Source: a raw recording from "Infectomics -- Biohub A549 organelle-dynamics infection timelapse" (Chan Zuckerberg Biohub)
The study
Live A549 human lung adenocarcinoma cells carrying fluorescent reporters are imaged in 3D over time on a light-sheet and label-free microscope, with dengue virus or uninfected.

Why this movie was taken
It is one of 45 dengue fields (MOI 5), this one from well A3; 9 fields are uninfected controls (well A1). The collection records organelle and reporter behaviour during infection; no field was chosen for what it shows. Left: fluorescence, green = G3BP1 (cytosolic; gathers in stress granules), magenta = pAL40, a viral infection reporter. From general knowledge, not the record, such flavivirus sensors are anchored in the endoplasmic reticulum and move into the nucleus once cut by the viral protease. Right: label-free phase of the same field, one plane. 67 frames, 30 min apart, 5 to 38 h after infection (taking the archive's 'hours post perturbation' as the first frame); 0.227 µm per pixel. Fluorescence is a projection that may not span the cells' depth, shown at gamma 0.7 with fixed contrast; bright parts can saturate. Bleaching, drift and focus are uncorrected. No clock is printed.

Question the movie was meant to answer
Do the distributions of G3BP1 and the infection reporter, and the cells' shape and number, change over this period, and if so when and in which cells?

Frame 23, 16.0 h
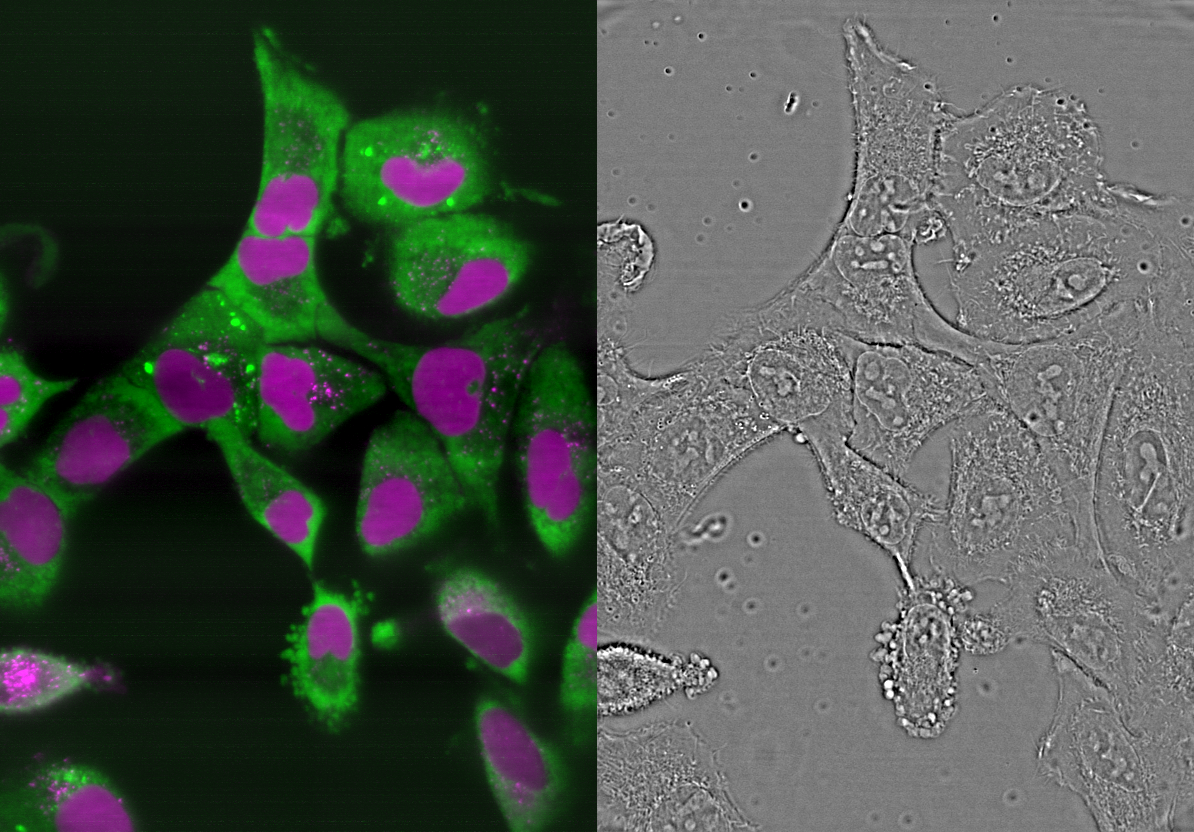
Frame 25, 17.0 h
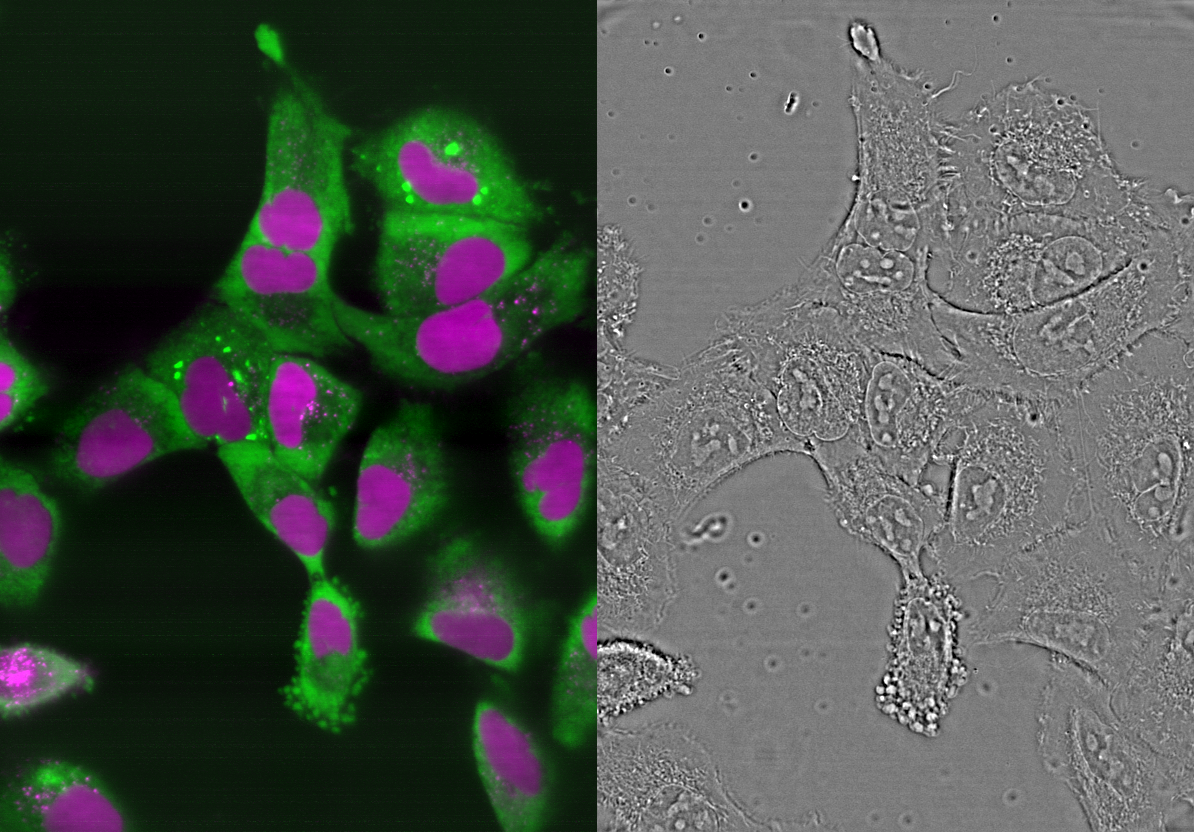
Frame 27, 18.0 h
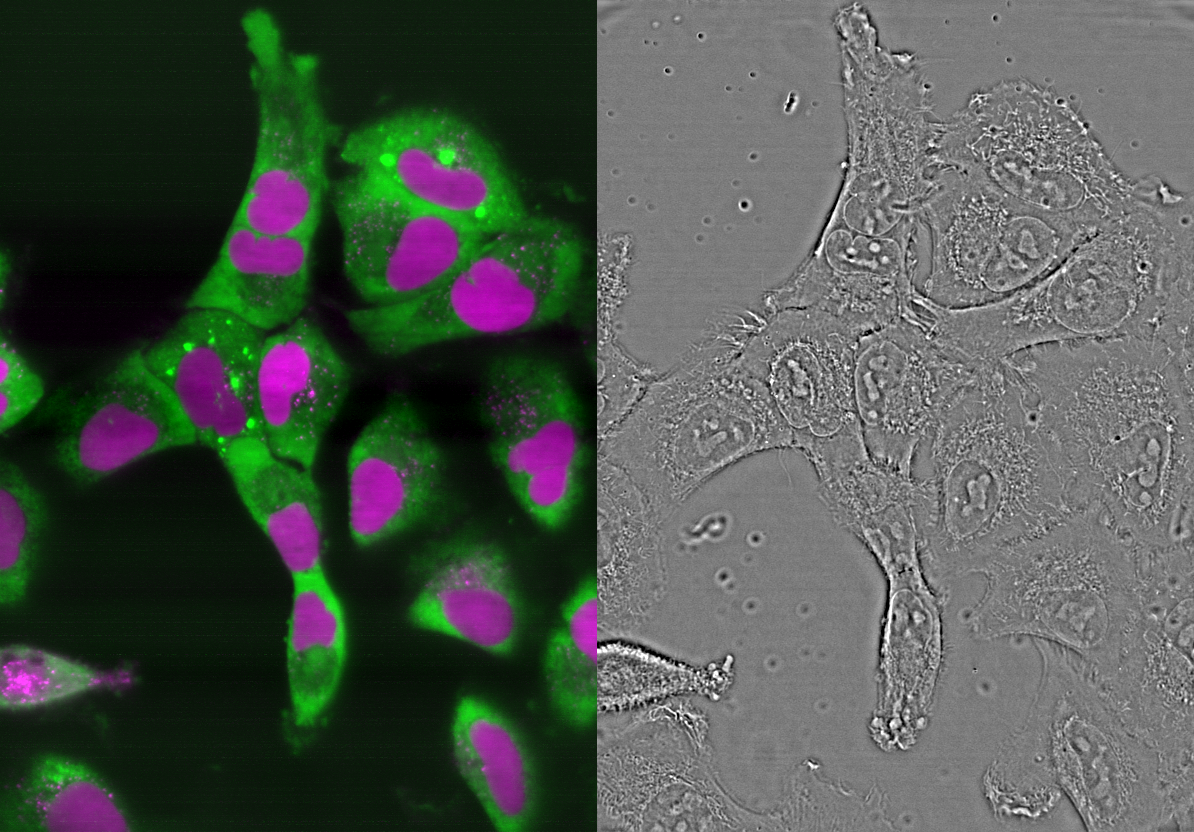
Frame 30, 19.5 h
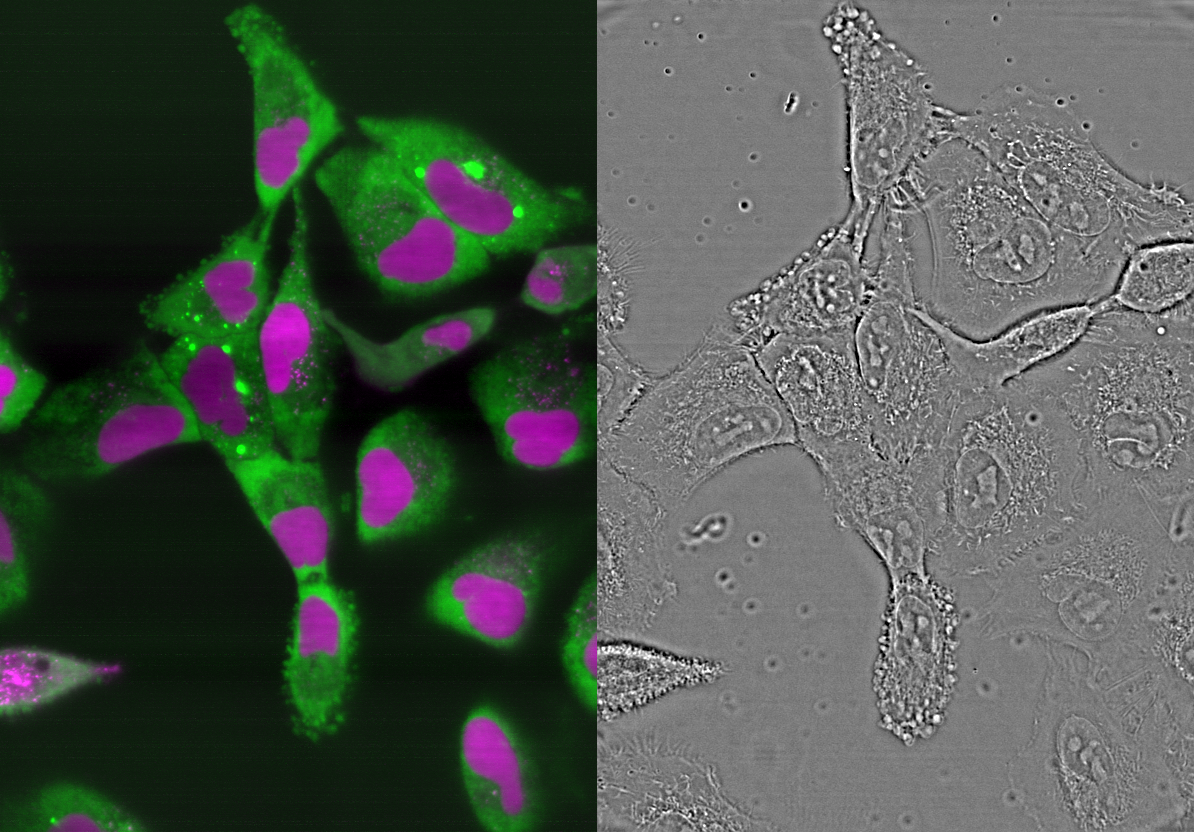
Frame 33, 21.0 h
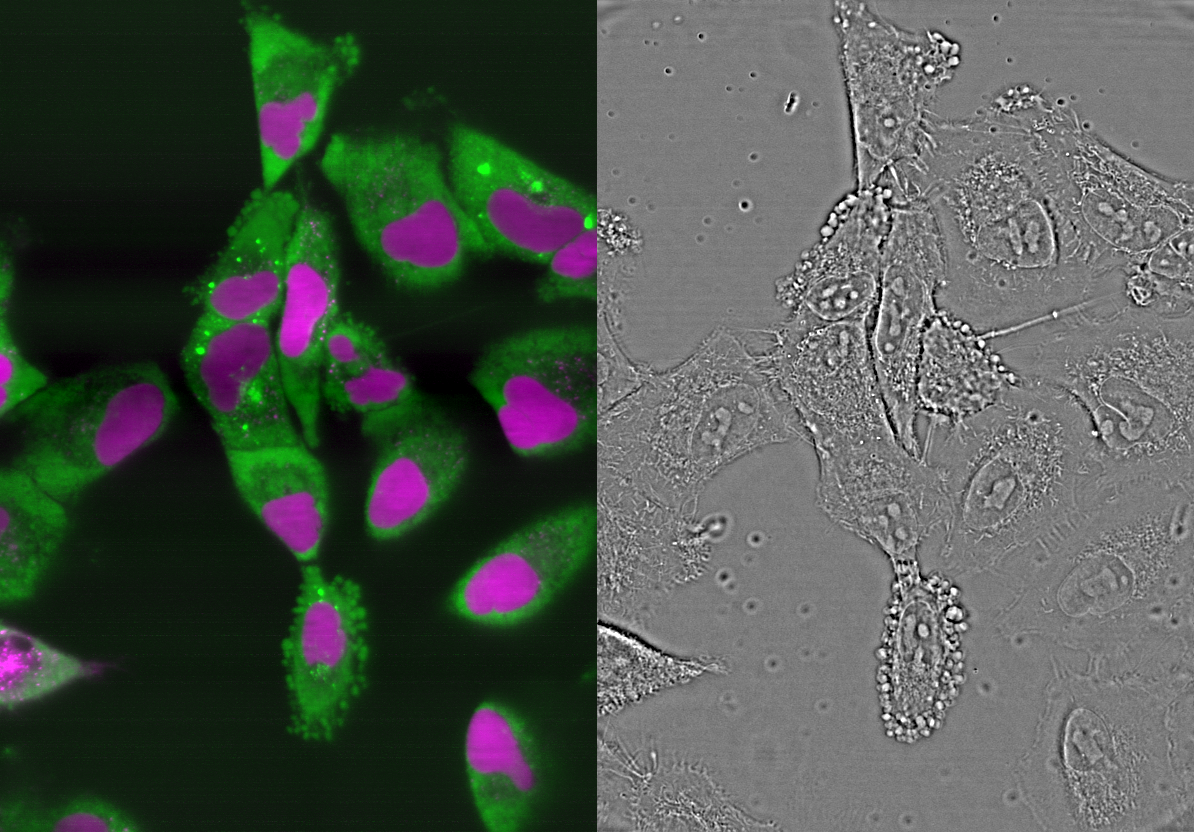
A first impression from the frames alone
Nuclear pAL40 falls after a cell starts forming G3BP1 foci, while focus-poor nuclei stay bright. Seen: the upper-right nucleus was bright when its foci began (15.5-16 h) but was clearly dim by 23-25 h. The inner daughter dimmed after 19.5 h. The paired and multilobed cells, smooth at that time, stayed bright. The left paired cell gained foci at about 31 h and had lost about half its 22 h signal by 38 h. Bleaching shared across the field does not easily explain a decline that starts at different times in different cells. Inference: foci may mark translational arrest, after which a turning-over nuclear reporter is not replaced, so nuclear pAL40 would integrate protease release and host synthesis and would be a poor scale of viral load. Against this, the large cell beside the upper-right cell dimmed before its 25.5 h mitosis with hardly any foci, and spreading can dilute a projected nuclear signal.

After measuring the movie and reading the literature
Infection reporter fades faster in granule-forming cells
In 28 of 33 dengue-exposed cells the nuclear infection signal fell faster after G3BP1 clumps appeared than in clump-free cells filmed at the same time, but in 15 of 36 clump-forming cells the fall began before the clumps, and clump-free cells fade too.

Dengue protease cuts the reporter and, by general knowledge of such sensors, lets it enter the nucleus. In the main field 10 of 14 long-tracked nuclei peaked between 15 and 25 h. Across four infected fields, 30 of 32 cells followed to 36.5 h or later ended at or below 86% of their peak, with or without G3BP1 foci.

First, what went against the finding. In the main field five of nine foci cells dimmed before foci and four after. Both elongated-cell daughters dimmed first, and one left paired cell brightened while its foci formed. The multilobed cell lost a third of its signal without clear foci. Compared with focus-free cells of that field, the effect is not significant there, and seven of nine cells were already falling faster before foci. Over all fields, decline preceded foci in 15 of 36 cells and the peak did in 28 of 36. Shuffling the delay from nuclear entry to foci among cells gives an equally large bend, so foci onset is not shown to be a turning point. Between 23 and 38 h, cells with early foci and cells without do not differ significantly.

The upper-right cell does dim after foci, 0.49 to 0.21 in ten hours. Its nucleus spread by about 60% from 16 to 22 h while summed signal stayed flat, so projection can account for the early dimming; later loss was real in both measures.

What stands is an association. After onset, 28 of 33 cells lost median signal faster than focus-free cells of the same field and time, with matching courses before. In the three other fields, scored on green alone and pooled, it was 23 of 25. Matching on entry time keeps the median effect (25 of 31), but summed signal then shows none (15 of 31). The projection type is unknown, so a contribution from nuclear shape stays open. Bleaching shared by a field cannot give the difference, and uninfected whole-cell reporter was roughly level after 13 h.

I read foci and dimming as two late signs of one infection course. Lost host protein synthesis is a plausible link but untested: nothing here measures translation, reporter half-life or granule identity. The nearest paper opened reports late, PKR-dependent translation arrest in DENV4-infected A549 (PMC10653888); another finds repression uncoupled from stress granules (PMC5225315). A similar reporter was followed for only 20-24 h and rose (PMC9640912). Left as new is the late per-cell fall and its association with foci, in the cells counted here. The practical caution is narrow: in these four fields, late nuclear brightness was not a monotonic measure of time after infection, and viral load was not measured.

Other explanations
1. Foci mark a cell-specific translational arrest that starts the decline (first reader's inference), about 20%. For: faster median fall after but not before onset in pooled data (28 of 33); PKR-dependent loss of puromycin signal is published in DENV4-infected A549. Against: decline before foci in 15 of 36, peak before foci in 28 of 36, never-foci cells fall, partner 87 rises during foci, shuffle test null, main field null, fixed-window slopes not different. Cytoplasmic G3BP1 does not fall faster after foci; it is slightly higher than in matched controls (p about 0.04), which an arrest need not contradict if G3BP1 is stable. Untested: translation.
2. Nuclear spreading or flattening seen in projection, about 20% as the main cause of the difference and a certain contributor. For: cell 0 to 22 h; the difference vanishes in summed signal under the strictest match. Against: nuclear area does not grow more in foci cells overall (p=0.24 at 4 h, 0.89 at 6 h), and summed signal differs at 6 h against same-field (p=0.004) and stage-matched controls (p=0.014), though not at 4 h (p=0.10, 0.20). If the projection is a maximum or misses depth, summed signal is not a total, so this rival stays open.
3. Bleaching or a frame-wide change, about 5% for the difference between cells. For: a common fall in infected fields after about 20 h. Against: same-field same-time controls; uninfected whole-cell magenta roughly level from 13 to 38 h in two fields, though one fell before that. Bleaching without resupply could still add to the loss.
4. Scoring bias or infection timing. Green-only scoring in the other fields gave the stronger effect (23 of 25), which argues against magenta bias; brief foci missed at 1.5 h steps would blur the classes.

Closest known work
PMC10653888 (nearest; opened, passages): A549 with DENV4; eIF2alpha phosphorylation after 12 h, peaking at 24 h, PKR-dependent, with late loss of puromycin incorporation. Same cell line and time window; no live foci, no protease reporter.
PMC5225315 (opened, passages): dengue represses host translation, uncoupled from stress granules; none detected in Huh7, few sporadically oscillating ones reported earlier. Speaks against foci as the marker of arrest; no per-cell reporter course.
PMC9640912 (opened, passages): ER-anchored, protease-released nuclear reporter in dengue-infected U2OS; nuclear signal, relative to an ER marker, rises from about 8 h and linearly, over 20-24 h. Same kind of reporter; no late fall in the passages read, no G3BP1.
PMC6613768 (not opened, abstract only): Zika limits stress granules.
Left as new: the late per-cell fall of the nuclear reporter and its statistical association with G3BP1 foci, not found in five searches.

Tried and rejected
An automatic foci detector scored cell edges, blebs and texture (high at frame 1), so onset was scored by eye. Track identities were checked by overlay in the main field only; other fields through crops, and some edge or ambiguous tracks were left out. Nuclei touching the frame edge were dropped. A check included two cells (other4 15 and 28) with reporter over the whole cell; they were removed for a check. No bleaching correction: uninfected cells keep making reporter. Cells of a field and sister cells are not independent, so p values are optimistic, and many comparisons were made. Projection: the display is a projection of unknown kind that may miss depth; it cannot easily make pooled differences in the median with unchanged area, but it can make the dimming of a spreading cell such as cell 0, and no 3D data were available to exclude it. The first version's claim of a repeat in 3 of 3 movies was narrowed, because no per-field test was run.

